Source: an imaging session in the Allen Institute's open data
# Paid for almost nothing: upper motor cortex on the first day of a brain–computer interface

One neuron in a mouse's motor cortex was put in charge of a water spout, and the mouse was rewarded on 53 of 58 trials. That looks like mastery. Yet on 31 of those 53 trials the neuron produced no clear burst of activity while the spout approached. The threshold for moving the spout lay so low that the flicker of the cell's resting glow was usually enough to bring the water.

The session therefore shows the upper layers of motor cortex when reward arrives with little demanded in return. The circuit all but ignored the start tone and the approaching spout. It distinguished licks that brought water from licks that did not, through a small, scattered set of cells. Its largest events kept time with signs of body movement and not with the trials. The controlling neuron had a few lively episodes near the end, but gave no clear sign of learning.

## The circuit and the experiment

Layer 2/3 of motor cortex is a sheet of interconnected excitatory neurons, held in check by local inhibitory cells. They combine input from the thalamus and from sensory and frontal cortex, and they drive the deeper cells that project to the brainstem and spinal cord. Their activity changes during motor learning, but in natural movement nobody knows exactly what any one of them contributes. A brain–computer interface removes that uncertainty, because the experimenter decides which cell matters.

In the published version of this task, mice raise the activity of this "conditioned neuron" within tens of trials, while most surrounding cells change little. Its average response about doubles by the fortieth trial, and most of the spout's travel comes in a rush during the last second before reward (Daie and colleagues, bioRxiv preprint, 2026).

Here a two-photon microscope followed 427 neurons, 120 µm deep in the primary motor cortex of a head-fixed, water-restricted female mouse aged five and a half months. The experimenter's note reads "first day". The mouse made the calcium indicator GCaMP8s in Camk2a-expressing excitatory neurons. The indicator was tethered to ribosomes, a design that confines it largely to cell bodies and reduces stray signal from surrounding fibres (Grødem and colleagues, Nature Communications, 2023).

Each trial began with the spout withdrawing and a tone. The brighter the conditioned neuron, the faster the spout stepped forward. If it completed 13 steps within 10 seconds, the next lick released water. The following trial then waited for the neuron to fall quiet. The task lasted 13 minutes.

A "burst" below means a calcium transient that rose at least five times above the noise, probably reflecting several spikes. Sizes are given as ΔF/F, the change in brightness as a fraction of resting brightness. Activity was sparse. The median cell burst 1.6 times a minute, a typical burst lasted 0.8 seconds, and about 3% of cells were active at any moment.

## The spout mostly moved without the neuron's help

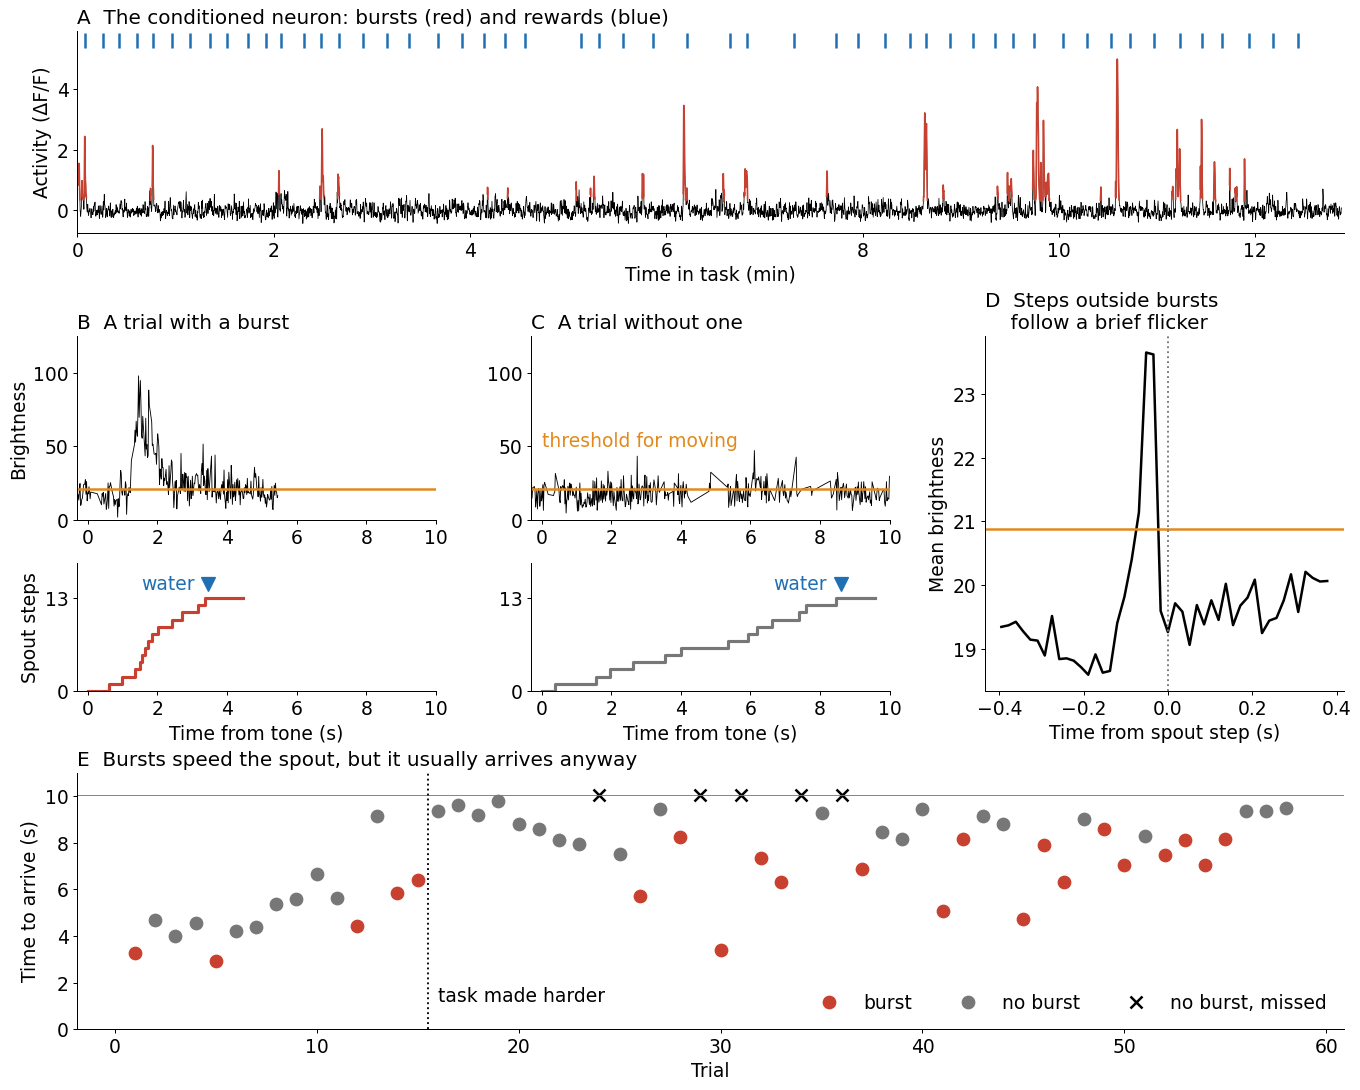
The conditioned neuron burst 41 times, which placed it among the most active tenth of the population. Even so, it was bursting for under 6% of the time the spout was approaching, and only 14% of the spout's steps fell within a burst. Counting much smaller transients raises that share to about a fifth, and still leaves 20 rewarded trials with no event at all.

The other steps followed a flicker of brightness about 50 milliseconds long (panel D). Calcium transients in these cells last many times longer, so the flicker is almost certainly measurement noise. It mattered because the threshold sat inside the range of the cell's resting glow. The published task places it at the resting median, so some creep is built in. Here the signal was above threshold for 75% of a minute of rest before the task. Between bursts the spout crept forward at an average of 1.5 steps per second, and success required only 1.3.

Performance followed the level of that glow. The cell's resting brightness fell by 30% over roughly the first three minutes, against 5% for the median cell. A shift of focus, bleaching or a fall in low-level firing could each be responsible. The approach slowed from 4.0 seconds in the first five trials to 5.8 seconds in trials 11 to 15. Around then the interface's sensitivity was cut by a quarter, and the median approach thereafter took 8.5 seconds.

The neuron did have real influence. Its bursts drove the spout at 4.1 steps per second. From trial 16 onward, trials with a burst took a median of 7.0 seconds and trials without one took 9.3. All five misses lacked a burst, and each ended one step short. Twelve of the 52 imaged rewards came within a second of a burst, where chance would give five. A link between this cell and water existed, but a burst typically bought about two seconds on a reward that was usually coming anyway.

## The neuron gave no clear sign of learning

The conditioned neuron showed no reliable response to the tone; in the published task such cells are chosen for being active yet weakly tuned to the trial's start. It burst somewhat more often during the approach than outside it, 3.8 against 2.5 times a minute, a difference within the range of chance (p = 0.15). Its average activity during the approach did not rise across trials (rank correlation 0.09), nor across the first 40, where published learning appears.

The last third of the session was livelier. The cell went from 2.4 to 4.6 bursts a minute, and its summed burst signal per minute tripled, one of the dozen largest gains among the 427 cells. It burst during the approach on 11 of the last 19 trials, compared with 11 of the first 39. This is what the beginning of learning might look like.

Other observations argue for caution. Three episodes supplied 63% of the late activity, and a cell this irregular would produce such a rise by chance roughly one time in ten. Nor was the activity aimed at the approach. Late bursts were as frequent outside it as within it, 4.6 against 4.7 a minute. The three episodes fell mostly after the spout had arrived, so that 71% of the late signal could earn nothing, and the cell's two largest bursts both came after the water.

The cell ranked seventh in activity during the minute of rest and 49th in the task. That need not mean suppression. The 20 cells most active at rest lost about half their activity in the task, as expected when cells are picked for one lively minute.

The session thus gives no convincing evidence of learned control. A plausible reason is that reinforcement depends on a difference in outcome between firing and not firing, and here that difference was small.

## The circuit ignored the tone and the approach

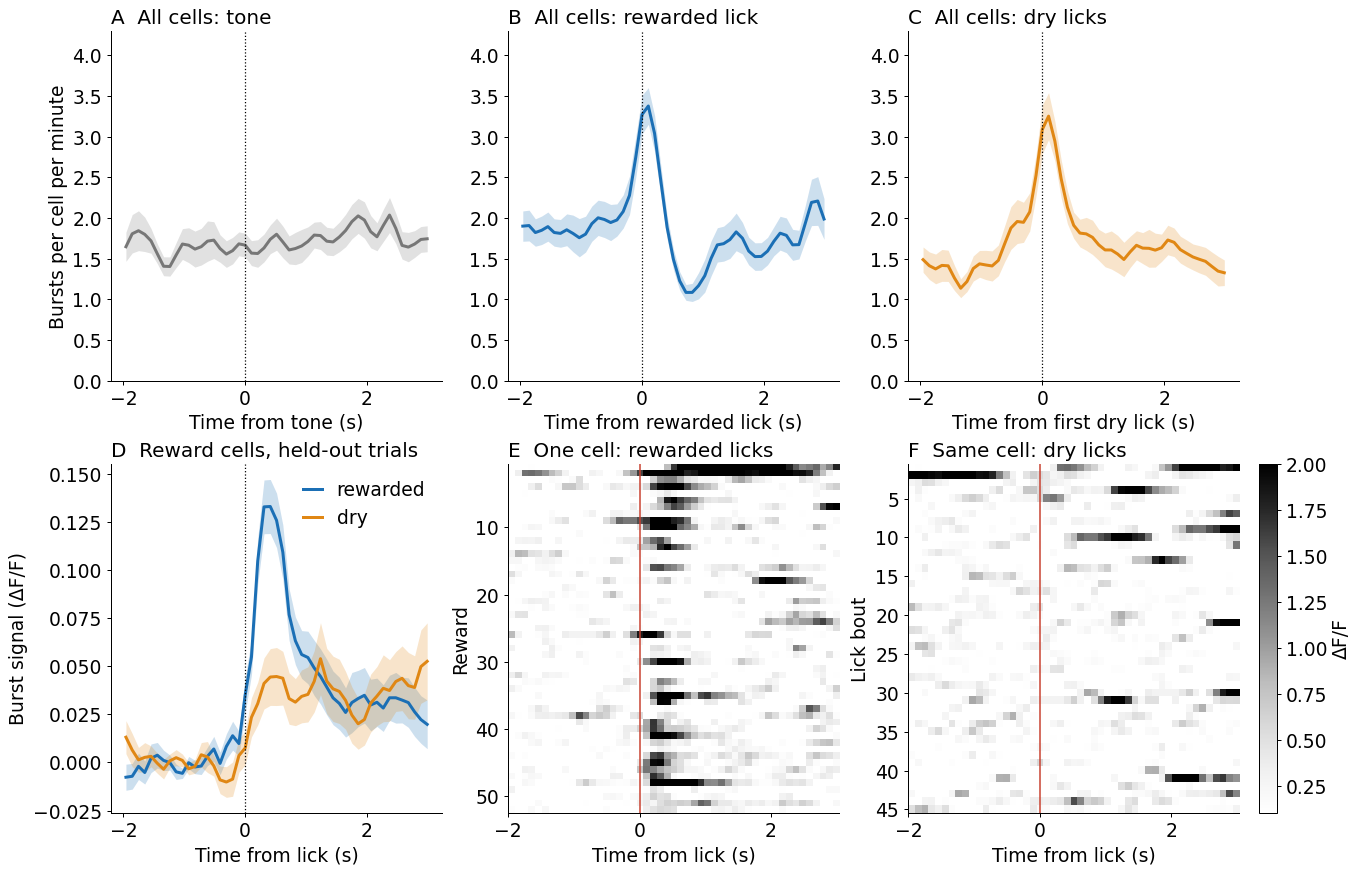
The tone announced a chance of water 58 times, and the population did not react (panel A). Cells burst 1.6 times a minute before it and 1.6 times a minute in the second after it. Only 3 of 427 cells changed reliably, and none did so when only bursts were counted.

The approach left equally little trace. No cell responded reliably to individual steps of the spout. Away from licking, the population held at 1.7 to 1.8 bursts per cell per minute from the far end of the track to the near end. Tone, spout position, licks and rewards together predicted more than 5% of the fluctuations, on held-out trials, in just 8 cells.

This contrasts with the published task, where mice train over successive days. There many neurons are modulated after the tone, and learning is thought to reroute activity that precedes the trial toward the conditioned neuron (Daie and colleagues, 2026). Motor cortex may respond to a sound mainly when the sound launches an action. In this mouse, waiting was enough. Responses too small for the indicator to reveal may still have been present.

## Water and dry licks recruited largely different cells

The population did respond when the tongue met the spout. In the 0.4 seconds after a rewarded lick, bursting rose from 1.9 to 3.2 per cell per minute. The mouse also made 45 bouts of dry licks, mostly at a spout that had not quite arrived, and these raised bursting from 1.5 to 3.1. By total activity, the onsets of the two events looked alike.

The cells involved mostly differed. The pattern of responses across the population repeated from one half of the rewards to the other (correlation 0.38), and from one half of the dry bouts to the other (0.25). Between rewarded and dry licks the correlation was close to zero.

Between 15 and 25 cells, 4 to 6% of the population, were reliably excited at reward, depending on how the response is measured. It peaked 0.3 to 0.4 seconds after the lick and had fallen by more than half at one second. Cells picked on half of the rewards brightened by 0.10 ΔF/F on the other half. During dry licks they brightened by 0.03 (panel D), about as much as the average cell, though a few responded clearly to both. The preference held against dry bouts with nearly as many licks as rewarded ones, and the cells responded fully when water arrived while the mouse was already licking. Individually they were unreliable. The typical reward cell burst at one reward in eight. The most dependable burst at 25 of 52 rewards and 4 of 45 dry bouts (panels E and F).

A brief lull followed the water. Between 0.6 and 1.2 seconds after reward, with the mouse still drinking, bursting fell to 1.1 per cell per minute, about 40% below its earlier level. Dry licks produced no such dip. Local inhibition recruited by the first volley could cause it, as could the body going still during drinking.

The brain itself also moved at reward, and this imitated a far larger response. Taken at face value, 131 cells brightened and 51 dimmed. Which way a cell went was well predicted by how it brightened or dimmed as the focus slowly drifted over the session (rank correlation 0.60), the mark of cells sliding through the focal plane. The numbers above describe what remains once that movement is discounted, when the correlation falls below 0.1.

Responses to water that licking alone does not reproduce are known from the dendrites of sensory cortex in trained mice (Lacefield and colleagues, Cell Reports, 2019). The cells here might carry similar news of the outcome, which a learning circuit would need. They might equally register water in the mouth, the click of the valve or a change in jaw movement. The brain shifted in opposite directions in depth during drinking and dry licking, which suggests that the two were physically different acts.

## The largest events came with signs of movement

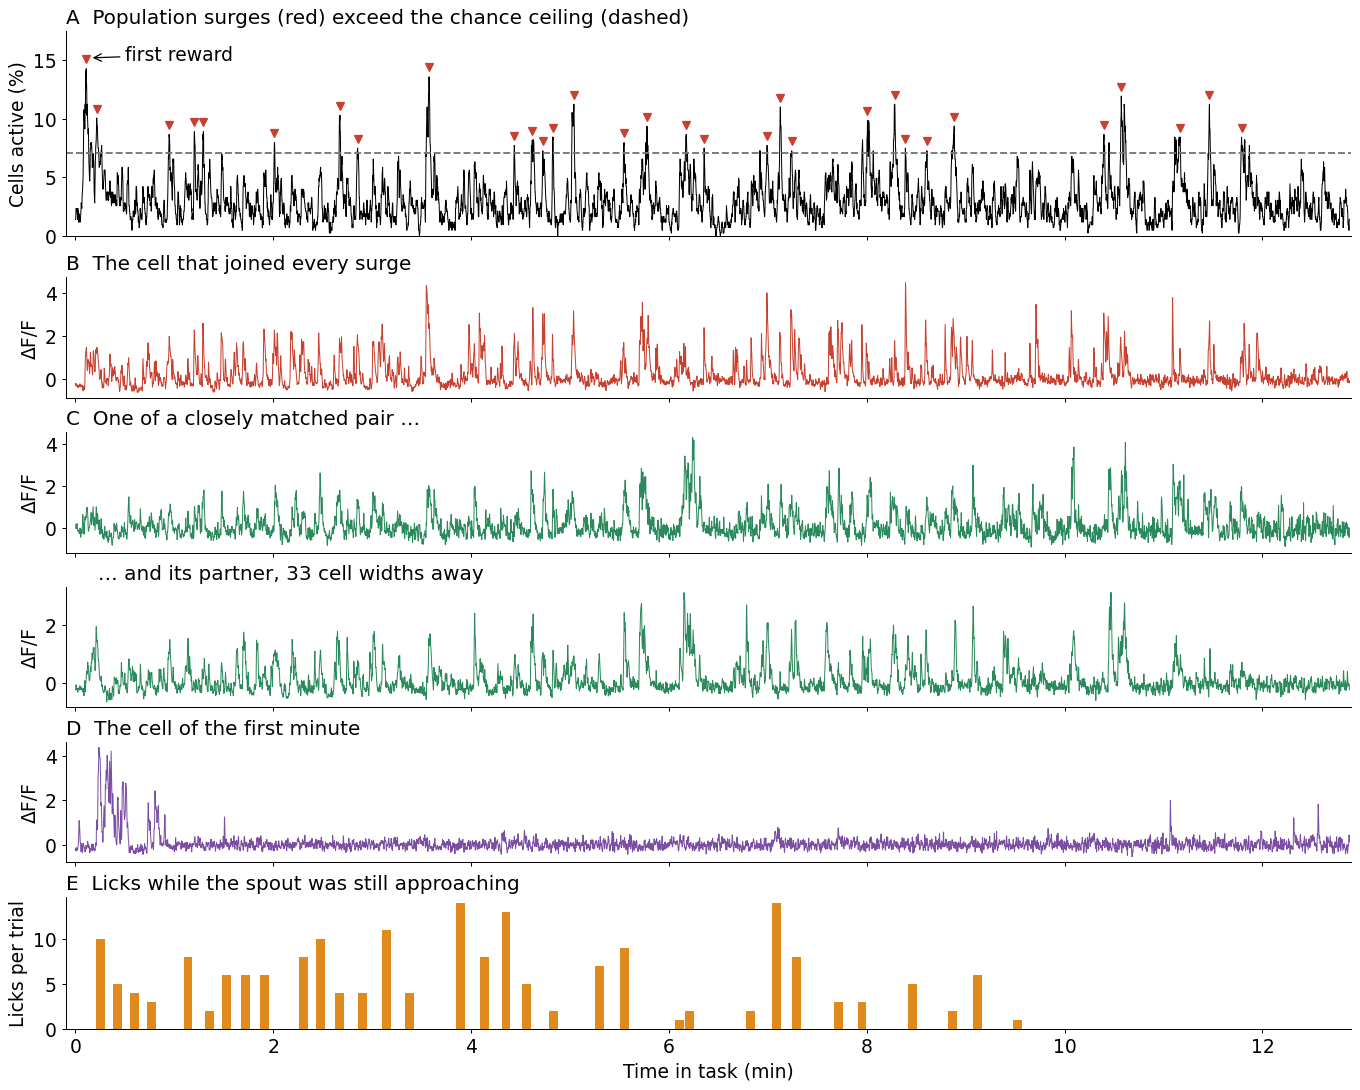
Thirty-one times, or about every 25 seconds, more than 7% of cells were active at once. Independent cells would rarely reach that level even once in a session. These surges were not tied to the trials. Two peaked within 1.5 seconds after a reward and three within 1.5 seconds after a tone, and chance predicts about three of each.

They were probably tied to movement. No video of the body or pupil was available, but small sideways shifts of the brain give a rough sign that the animal is moving. Twenty-six of the 31 surges came when this jostling was above its median. Population bursting tracked it with a correlation of 0.32, against 0.08 for licking. The link was just as strong for the very largest bursts (0.34), which makes an optical artefact unlikely.

Each surge drew in about 15% of the cells over two seconds, against 9% in an average two seconds, and the membership kept changing. Two surges shared on average 26% of their cells, twice the overlap between random moments. A few cells were regulars, and one joined all 31 (panel B), although it was active in only 37% of two-second stretches overall. The task predicted almost none of this cell's fluctuations, whereas other neurons predicted 53%. Across the field, other neurons predicted more than 5% of the fluctuations in 118 cells, compared with the 8 cells for which the task did so.

Movement-related activity is widespread in the mouse brain and strongest in motor regions (Wang and colleagues, Nature Neuroscience, 2025). The surges may reflect shifts of posture or forelimb movements, accompanied by arousal. A core of cells may respond to almost any movement while the rest depend on its particular form. The conditioned neuron did not track the jostling (correlation −0.02), but it joined 9 of the 31 surges. That is about twice the chance level, much as for other cells.

## The first reward stood out, and then eagerness faded

The largest surge of the task surrounded the very first reward. In the following three seconds 126 cells were active, three times the median of 42 for later rewards, none of which exceeded 92. The rise began about half a second before the lick, so water alone did not start it. Activity took some 15 seconds to settle.

One cell belonged almost wholly to this opening (panel D). It fired long, large bursts from the second trial on, and produced 93% of its entire burst signal in the first minute. It stayed visible and gave a few isolated bursts ten minutes later, so it had not been lost from view. Surprise or a sudden rise in arousal is a natural guess for both the surge and the cell. Against a special role for novelty, surges of more than 110 cells also occurred without water, in the task and at rest, and cells that concentrate their activity in one short stretch turned up at other times too.

The mouse then became steadily less eager. It licked at the approaching spout on 24 of the first 30 trials and on none of the last 13 (panel E). Its delay in collecting water grew from a median of 0.2 seconds in the first 15 trials to 1.1 seconds in the last 13, even though the drops had been made larger. It may have been growing sated, or learning that early licks were useless.

The circuit did not wind down with it. Cells burst 1.7, 1.7 and 1.9 times a minute in successive thirds of the session. The reward cells showed no reliable decline, although the larger drops could have masked one.

## Neighbours were only slightly more alike

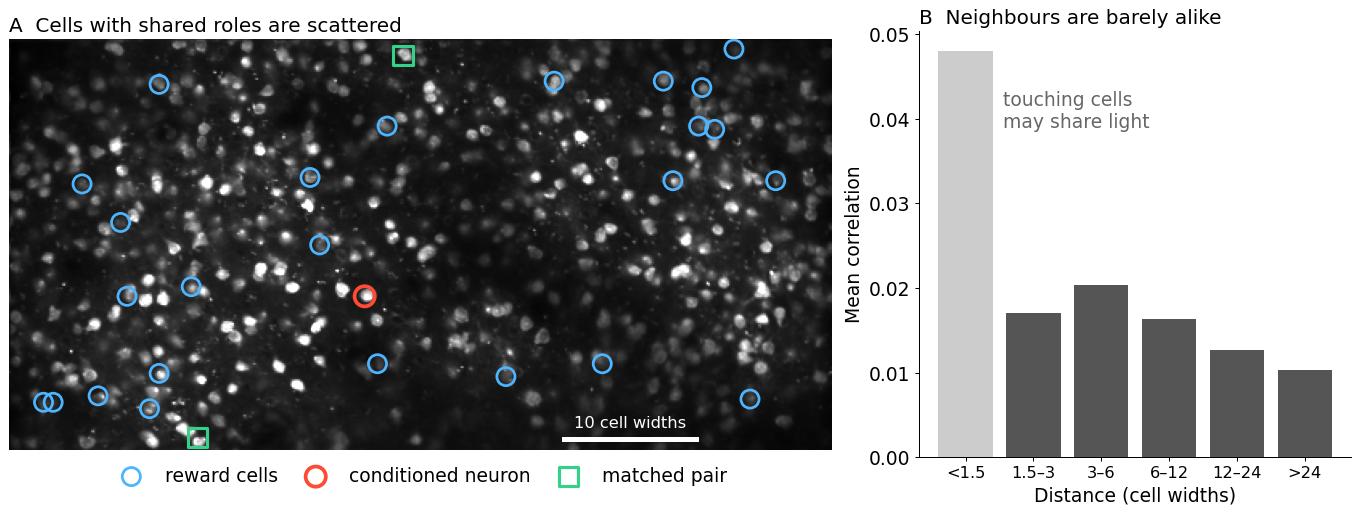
With distance measured in cell-body widths, the mean correlation of second-to-second activity was 0.020 for cells three to six widths apart and 0.010 for cells more than 24 apart. The gradient was well beyond chance, but both values are tiny. Touching cells reached about 0.05, some of which may be shared light. The reward cells were spread across the whole field with no clustering.

Strong partnerships were rare. Only 262 of about 91,000 pairs had a correlation above 0.3, some ten times the number chance would give. They were about twice as common among neighbours as among the most distant cells. Distant pairs are so much more numerous, however, that the median separation of partners was 19 cell widths, against 23 for all pairs. Many matches were partly luck, since a few coincident bursts can make sparse cells look alike. Pairs picked for a strong match in the first half of the session fell from 0.38 to 0.11 in the second, still ten times the usual value. The closest match was lasting. Two cells on opposite edges of the field, 33 widths apart, rose and fell together with a correlation of 0.80 in the first half and 0.71 in the second (panel C of the previous figure).

Stimulating small groups of neurons in this layer excites cells within about 60 µm and has weaker, often suppressive effects farther away (Daie and colleagues, 2026). Such local wiring could produce the shallow gradient. The distant partners may instead share a long-range input related to a particular movement.

## What this session adds

These are observations from one field in one mouse over 13 minutes. They show a circuit in which reward-related cells, population surges and a usable conditioned neuron were all present, while activity tied to the start and course of a trial was almost absent. Whether that absence is normal for a first day, or followed from how little the task demanded, cannot be settled here. The session does establish that a 91% success rate need not mean control, since 86% of the trials without a burst were rewarded too.

